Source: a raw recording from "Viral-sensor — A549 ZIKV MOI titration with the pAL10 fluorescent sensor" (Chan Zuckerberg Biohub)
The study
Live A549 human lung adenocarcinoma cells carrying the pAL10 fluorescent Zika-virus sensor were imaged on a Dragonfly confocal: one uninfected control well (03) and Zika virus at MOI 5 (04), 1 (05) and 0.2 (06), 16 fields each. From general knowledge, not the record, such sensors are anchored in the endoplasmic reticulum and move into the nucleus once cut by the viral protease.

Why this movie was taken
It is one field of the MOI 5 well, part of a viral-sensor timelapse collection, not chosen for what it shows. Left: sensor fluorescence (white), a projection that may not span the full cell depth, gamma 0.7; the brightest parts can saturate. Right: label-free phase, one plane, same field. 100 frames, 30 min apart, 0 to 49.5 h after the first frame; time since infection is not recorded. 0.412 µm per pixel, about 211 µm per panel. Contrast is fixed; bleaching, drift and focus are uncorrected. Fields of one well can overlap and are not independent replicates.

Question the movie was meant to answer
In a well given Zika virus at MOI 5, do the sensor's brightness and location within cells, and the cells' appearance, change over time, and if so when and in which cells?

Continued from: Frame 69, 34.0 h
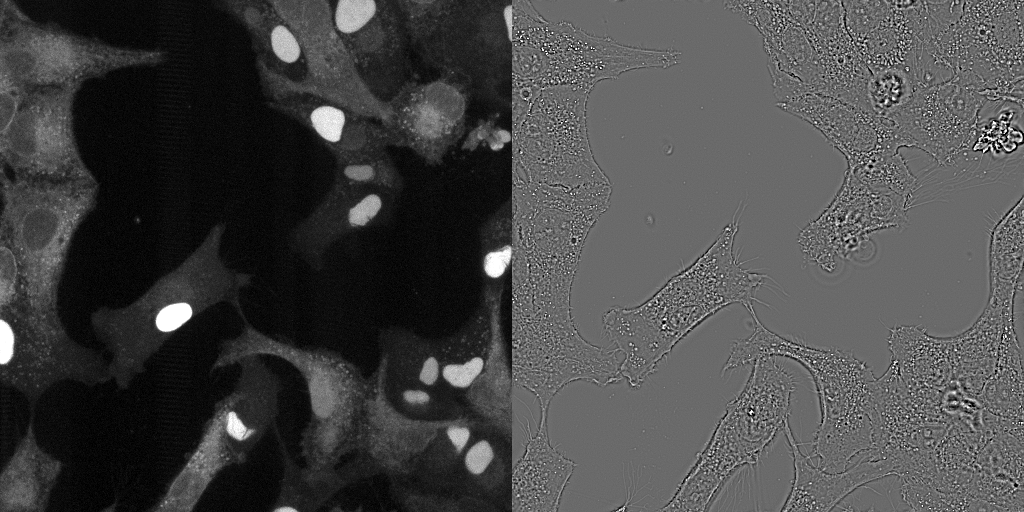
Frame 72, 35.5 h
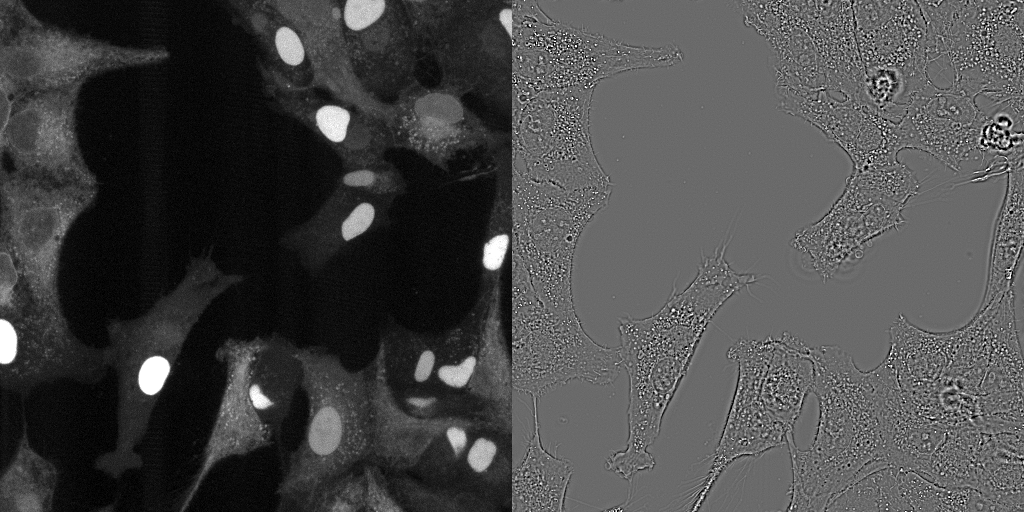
More late responders are now crossing the detection threshold, so protease build-up remains asynchronous. The reticulated cell draws in the long arm over its neighbour and spreads, and its nucleus becomes a broad, smooth oval well above the cytoplasm by 35–35.5 h, strengthening the earlier call. In the upper right, a spotted cell's nucleus, only slightly brighter than its surroundings at 34 h, now stands out clearly. Bright cytoplasmic spots persist in both, probably ER clusters or uncleaved sensor. Interior left-group nuclei stay dim.

The creased nucleus is now a crescent cupping a large, smooth, dim oval in its own cell. It stays pushed aside as the spindle cell advances alongside, so a perinuclear mass probably deforms it, though crowding may contribute. At lower right, one small post-mitotic nucleus breaks up at 35 h and is a thin sliver by 35.5 h, perhaps folding or fragmenting.

The crawler's trailing thread detaches as it extends a new lamellipodium downward, its nucleus intact. The dead upper-right remnant compacts and loses residual sensor, consistent with leakage or degradation.

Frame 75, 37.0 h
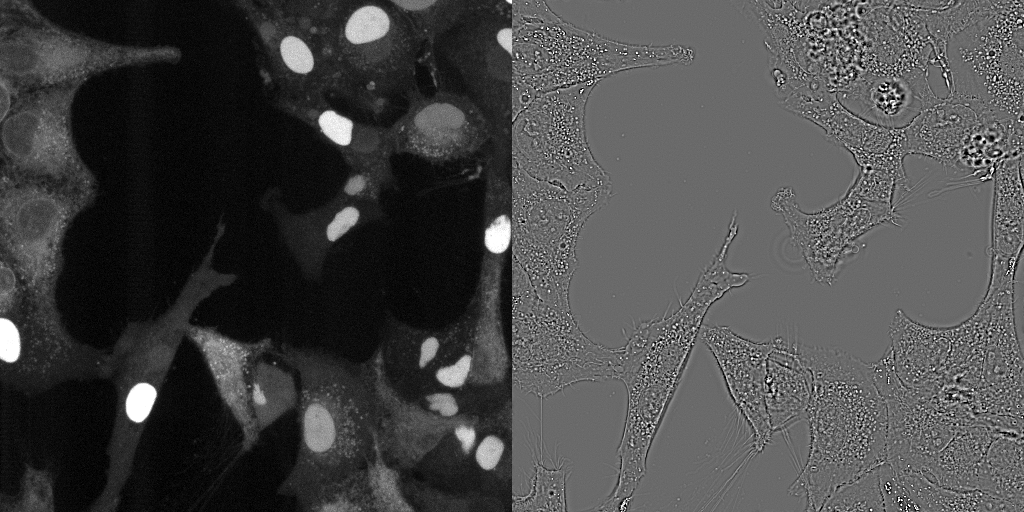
The cell with the crescent nucleus has probably lost its nuclear barrier and may be starting to die. Its nucleus holds strong signal until 36.5 h, but by 37 h is a small, dimmer, irregular body as the cell contracts and its cytoplasm brightens. Freed fragment flowing out through a ruptured or leaky envelope fits, with contraction adding brightness. The ragged remnant argues against ordinary mitosis, but earlier recoveries leave its fate open.

In the upper group, a cell overlapping two bright-nucleus neighbours probably lyses. By 36.5 h its band of cytoplasmic sensor is largely lost and coarse vesicles crowd the area, while both neighbouring nuclei persist. Overlap hides whether it had released sensor first.

The sliver-like nucleus at lower right reopens into a lobed body by 37 h, favouring folding over fragmentation. In the reticulated responder, cytoplasm dims and spots gather beside the still-bright nucleus, consistent with continued cleavage and ER reorganisation. Interior left-group nuclei remain dim and rimmed. The spindle cell pulls in its tail, leaving retraction fibres.

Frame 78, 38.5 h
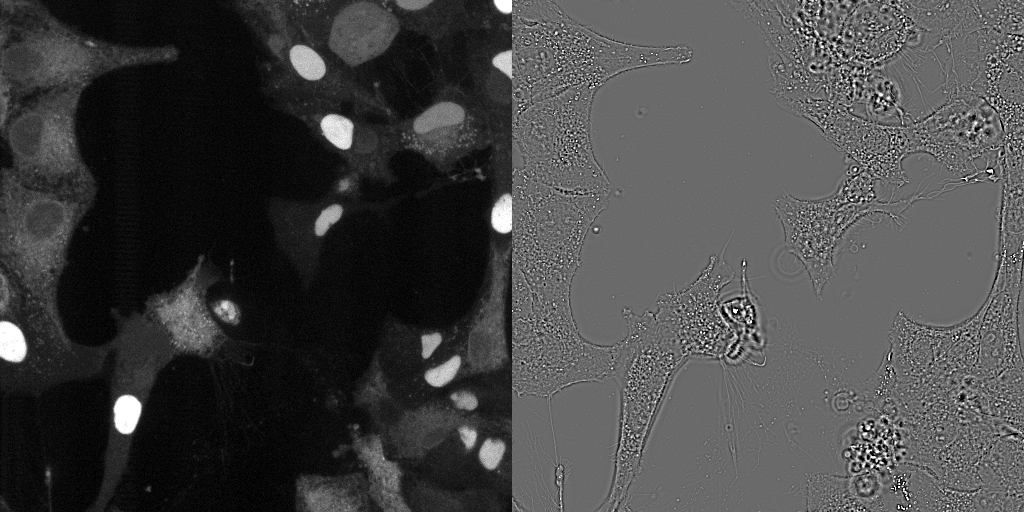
Neighbouring cells now die in quick succession, probably from late infection, and strong, prolonged sensor release is not required first. The reticulated responder, whose release became detectable only at about 33.5 h, contracts abruptly by 37.5 h with its nucleus still compact and bright. By 38 h it is a cluster of granular blebs without a distinct nuclear signal, resembling apoptosis, though later rupture is possible.

The cell with the collapsed nucleus also dies, settling its open fate: its sensor is nearly gone by 37.5 h as it peels into refractile blebs, and a compact body with patchy fluorescence remains against the spindle cell. That spindle cell survives, losing its neighbour and pulling forward over the crawler's front, which withdraws.

In the upper group, one bright nucleus persists through 37.5 h, then its signal fills an angular, retracting cell at 38 h and a rounded body at 38.5 h. The nuclear barrier has probably opened, but mitosis and early death both fit. Left-group nuclei stay dim and rimmed, so detectable release remains absent there.

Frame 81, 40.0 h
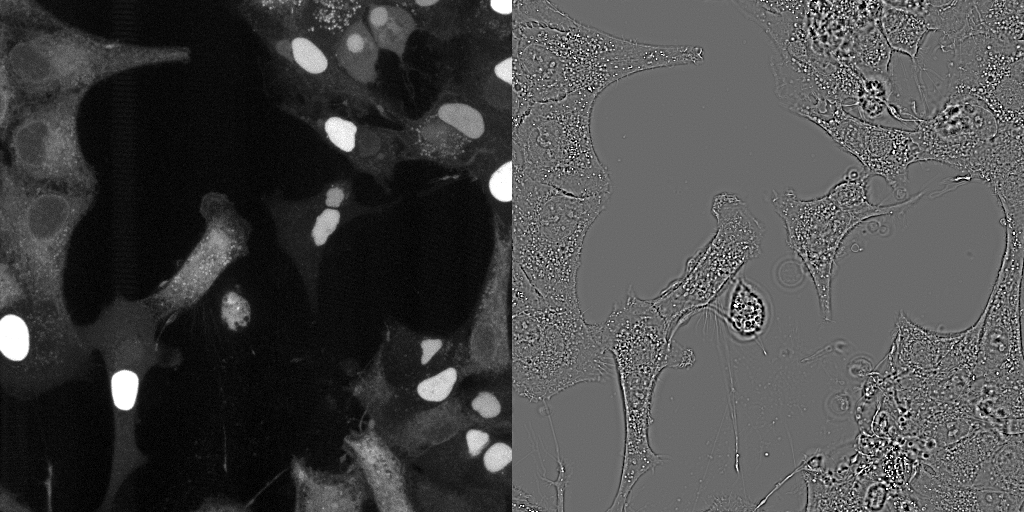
The rounded upper-group responder was in mitosis, which settles its open fate. It stays round, filled evenly with sensor, through 39 h and loosens into an irregular shape by 39.5 h. By 40 h it is two neighbouring cells, each with a small nucleus brighter than its cytoplasm. Freed fragment re-entering newly rebuilt nuclei fits, so a cell can still divide after strong release.

Death continues close by: a coarsely vesiculated cell at the top edge shows scattered bright sensor spots from 39 h, perhaps fragmented ER, though its fate is unclear. The remnant beside the spindle cell rounds into a body with dark vacuole-like holes and keeps some sensor, so its leakage is incomplete.

The spindle cell pushes out a broad lamellipodium from 39.5 h and elongates away from the remnant, its spotted cytoplasmic sensor showing no clear nuclear excess. Pressed against the central responder is a small separate cell with its own weaker nucleus. It rounds and blebs at 39 h while that nucleus fades to a patch, then flattens again with a smooth nucleus by 40 h, so it is stressed but not yet dead. Left-group nuclei remain dim and rimmed.

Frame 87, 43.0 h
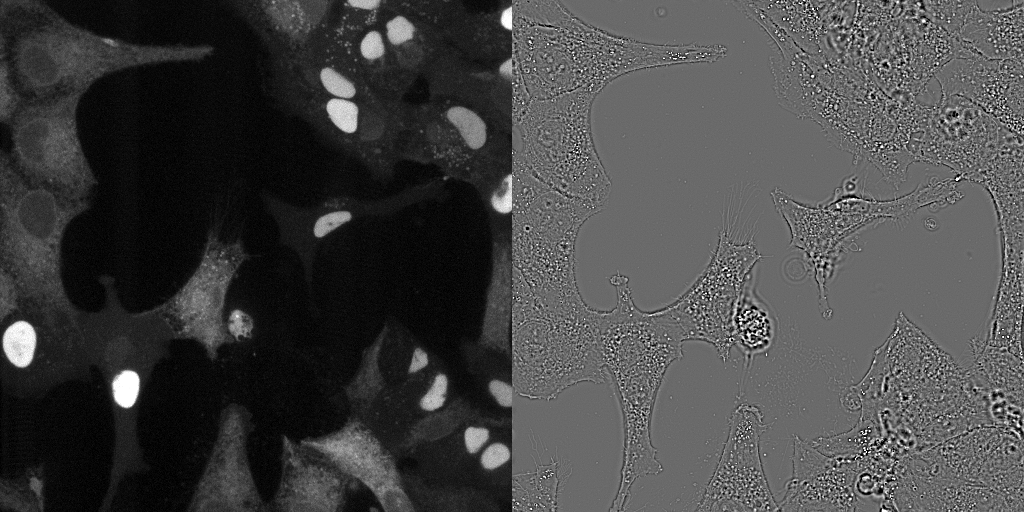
The upper-group division is now confirmed: both daughters' nuclei, small and only moderately bright at 40 h, are strongly bright by 41 h and stay so, as expected if rebuilt nuclei keep importing freed fragment. Two other bright nuclei nearby draw together by 42.5 h. Their boundaries overlap, so crowding is likelier than demonstrable fusion.

The small cell pressed against the central responder is failing. Its nuclear signal shrinks from 40.5 h, a bead separates at 41 h, and the signal turns patchy and leaves only faint spots by 43 h, while the cell contracts to a low mound on its neighbour. Nuclear breakdown in a dying cell fits, though rupture is not seen. The central responder's own nucleus persists but develops a long crease, probably folding as the cell elongates.

The spindle cell reverses direction. Its front withdraws from 41.5 h, leaving retraction fibres, and by 43 h it spreads against the shrinking remnant, perhaps beginning to engulf it. Another cell without obvious nuclear excess crawls in below. Left-group nuclei remain dim, so detectable release is still not universal.

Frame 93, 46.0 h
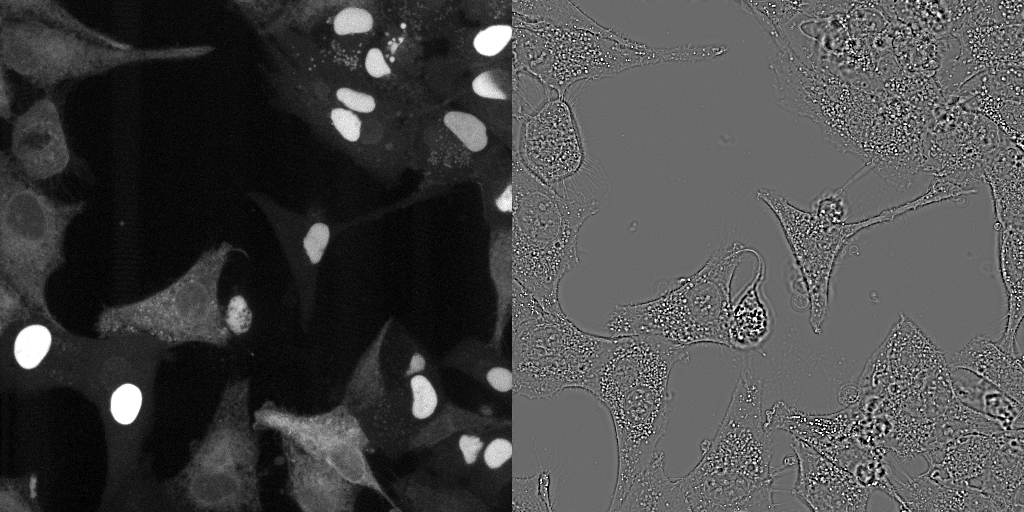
Strong responders and unresponsive cells are diverging, with one upper-group nucleus probably breaking up while a dim-nucleus cell appears to start dividing. Three bright nuclei cluster near the top through 45.5 h, but by 46 h one, probably belonging to a recent daughter, is replaced by small bright beads among coarse vesicles. Fragmentation during cell death fits, though the crowded cells overlap.

In the left group, a spread cell rounds up abruptly by 46 h, leaving retraction fibres. Its nuclear outline gives way to an irregular dark patch, probably condensed chromosomes excluding sensor, so early mitosis is likelier than death.

The spindle cell spreads back over the crawler's edge, and from 44.5 h its nucleus shows as a dim, rimmed oval, confirming no detectable release. A thin process loops around the remnant, but engulfment remains unshown.

The central responder's creased nucleus is smooth by 44 h, then indents and recovers again, supporting reversible folding. Its crawler neighbour's nucleus notches briefly at 44.5 h without losing signal.

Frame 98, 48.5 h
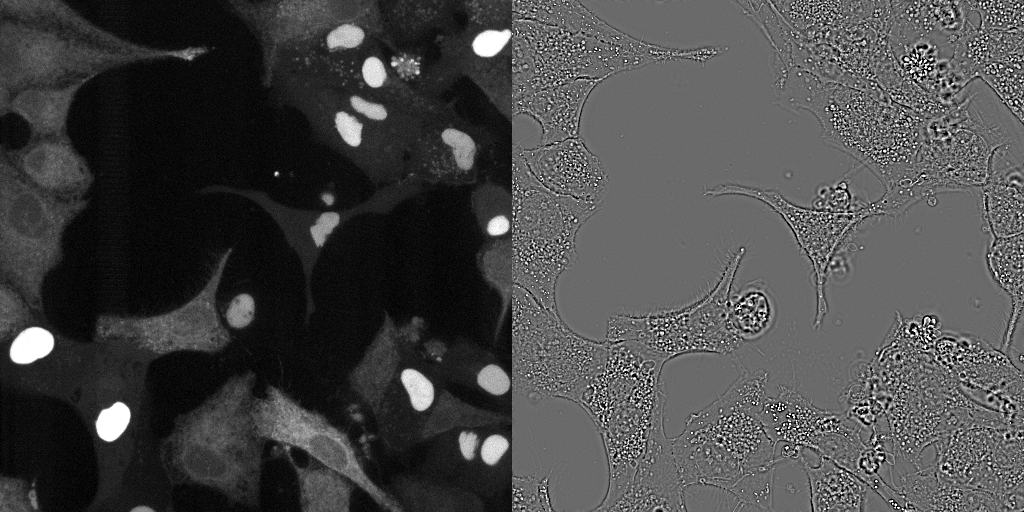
The left-group cell completed mitosis, confirming the earlier call: the rounded cell has become two narrowly joined bodies by 46.5 h, and these respread from 47 h. Through 48.5 h neither daughter shows a clear nuclear excess, so cell division alone does not trap the sensor in the nucleus.

Death continues among responders. At lower right, the small bright body beside a persisting nucleus has lost its signal by 46.5 h, and the area breaks into refractile blebs from 47 h; it was probably a dying cell's collapsed nucleus. In the upper group, beads gather into a granular ball by 48 h, supporting fragmentation. A bright nucleus at the right edge disappears by 48.5 h, leaving bare ground with fine fibres, so that cell retracted or died.

The spindle cell withdraws its loop by 47 h, weakening the engulfment idea, while the remnant rounds up and retains sensor. The central responder extends an arm as its nucleus becomes notched, probably another mechanical deformation.

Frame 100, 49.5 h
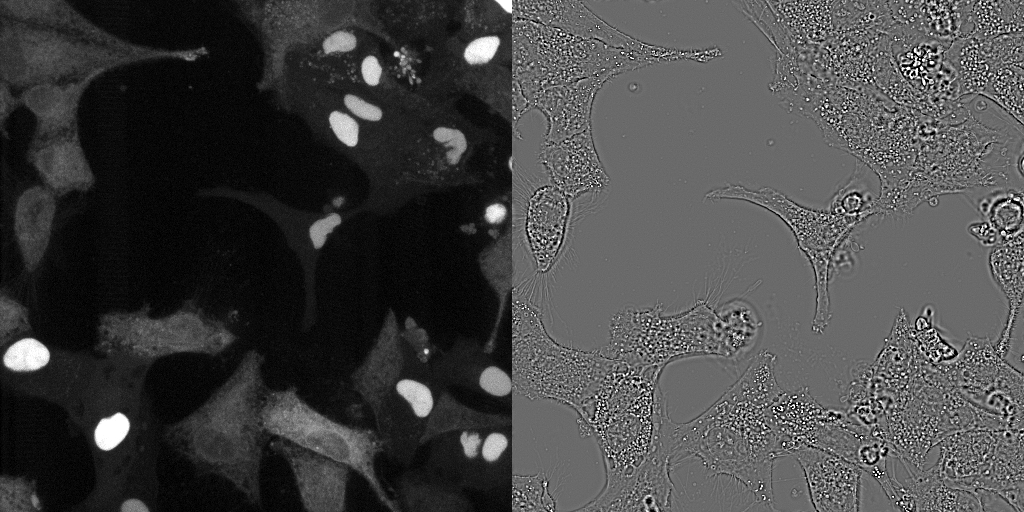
Infection ends this movie unevenly, with cells dying beside spread, strongly responding cells and others without detectable release. At the right edge, a responder's nuclear signal fills a rounded body by 49 h. By 49.5 h it is compact and bright, with separate blebs beside it. Nuclear barrier loss followed by apoptosis-like fragmentation fits better than mitosis.

The long-lived remnant beside the spindle cell finally loses almost all its sensor between 49 and 49.5 h as its refractile outline loosens, probably a late membrane rupture. The spindle cell withdraws its arm, leaving retraction fibres, and stays attached.

In the left group, a spread cell contracts into a teardrop held by retraction fibres, without nuclear excess; migration, early mitosis or stress could explain it. An upper responder's nucleus becomes crescent-shaped, while the central responder's notch smooths, again suggesting folding.

Across the movie, visible release began around 12 h and clear deaths around 25 h. Release often preceded damage, but this field alone cannot show that infection caused each death.

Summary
A549 cells translate Zika RNA at the ER, where this sensor is probably anchored. If the viral protease cuts it, the freed fragment should enter the nucleus. At 0–6.5 h the sensor stayed cytoplasmic and nuclei were dim, while cells crawled and one divided at 5–5.5 h. By 12–13 h the first nuclei became brighter than their cytoplasm, and by 18.5 h more had joined, including recently divided cells. Release was asynchronous: one late cell responded only at about 33.5 h, and left-group cells remained dim-nucleated to the end.

Responders kept crawling and dividing. Their nuclear signal spread through the cell at mitosis, then returned about 2 h later as nuclei re-formed (20.5–23 h, 29–30 h, 38–40 h). Perinuclear masses, vacuoles and deformed nuclei appeared from about 18–25 h. The first clear deaths came at about 25–28 h and recurred to 49.5 h, by blebbing or by ballooning with sensor loss. Some intensely bright cells survived throughout, so infection, if it drives these changes, acts at very different rates in different cells.

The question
Largely answered for this field. Sensor location clearly changes: nuclei are dim at 0 h, several are bright by 21.5 h, and many are at 31, 38.5 and 49.5 h, mainly in the upper and lower-right groups and the crawling cell. The left group keeps cytoplasmic sensor and dim nuclei, with no clear nuclear excess at 49.5 h, although bright nuclei do lie at its lower margin. In strong responders nuclear brightness rises, in some while cytoplasm dims. Cell appearance changes later, with vesicles, blebs and remnants. Two uninfected fields imaged the same way show no such change: their nuclei look dim at each time compared up to 49.5 h, and at most two compact objects per time reach a brightness that 11–18 reach here from 20 h. Uninfected cells keep spreading, to cover about 70–85% of their fields, whereas here coverage rises from 15% to about 40% by 20 h and then stays between about 40 and 50%. Release therefore probably depends on infection. This field still cannot show what killed each cell: it has no independent infection marker or known infection time, fields differ in starting density, and cells enter and leave.

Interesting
1. Responders divide after strong release, and most daughters regain bright nuclei. Sensor cleavage therefore does not immediately block the cell cycle, and mitosis briefly hides a positive cell. I am fairly sure. Some nuclei rebuild irregularly: one daughter at 32.5 h assembled its nucleus from two bodies, and where one daughter lay after a 22 h division only a small, weak, nucleus-like body appeared. Whether infection causes this is unknown. A chromatin marker with lineage tracking, compared with the control well, would test division rate and errors.

2. Smooth perinuclear bodies sit in nuclear hollows, and some nuclei fold and reopen without losing signal. Replication compartments or reorganised ER may press on nuclei, since Zika gathers ER into large perinuclear compartments [PMC10754076], while migration and crowding add force. Deformation is clear; its cause is uncertain. Staining dsRNA, NS3, ER and lamin, or correlative electron microscopy, would test this.

3. Death does not track release simply. The reticulated cell died about 4 h after detectable release, whereas the crawler stayed bright for roughly a day and survived. In A549 cells with a similar reporter, more than half died within 16 h of nuclear entry and cells without it rarely died [PMC5850402], so survivors like the crawler are worth explaining. Innate sensing may set the outcome, since losing RIG-I makes A549 cells more prone to Zika-induced apoptosis [PMC7349056]. I am moderately sure of the mismatch, not its cause. Tracking many cells with caspase and membrane-integrity dyes, with a viral protease inhibitor, would test it.

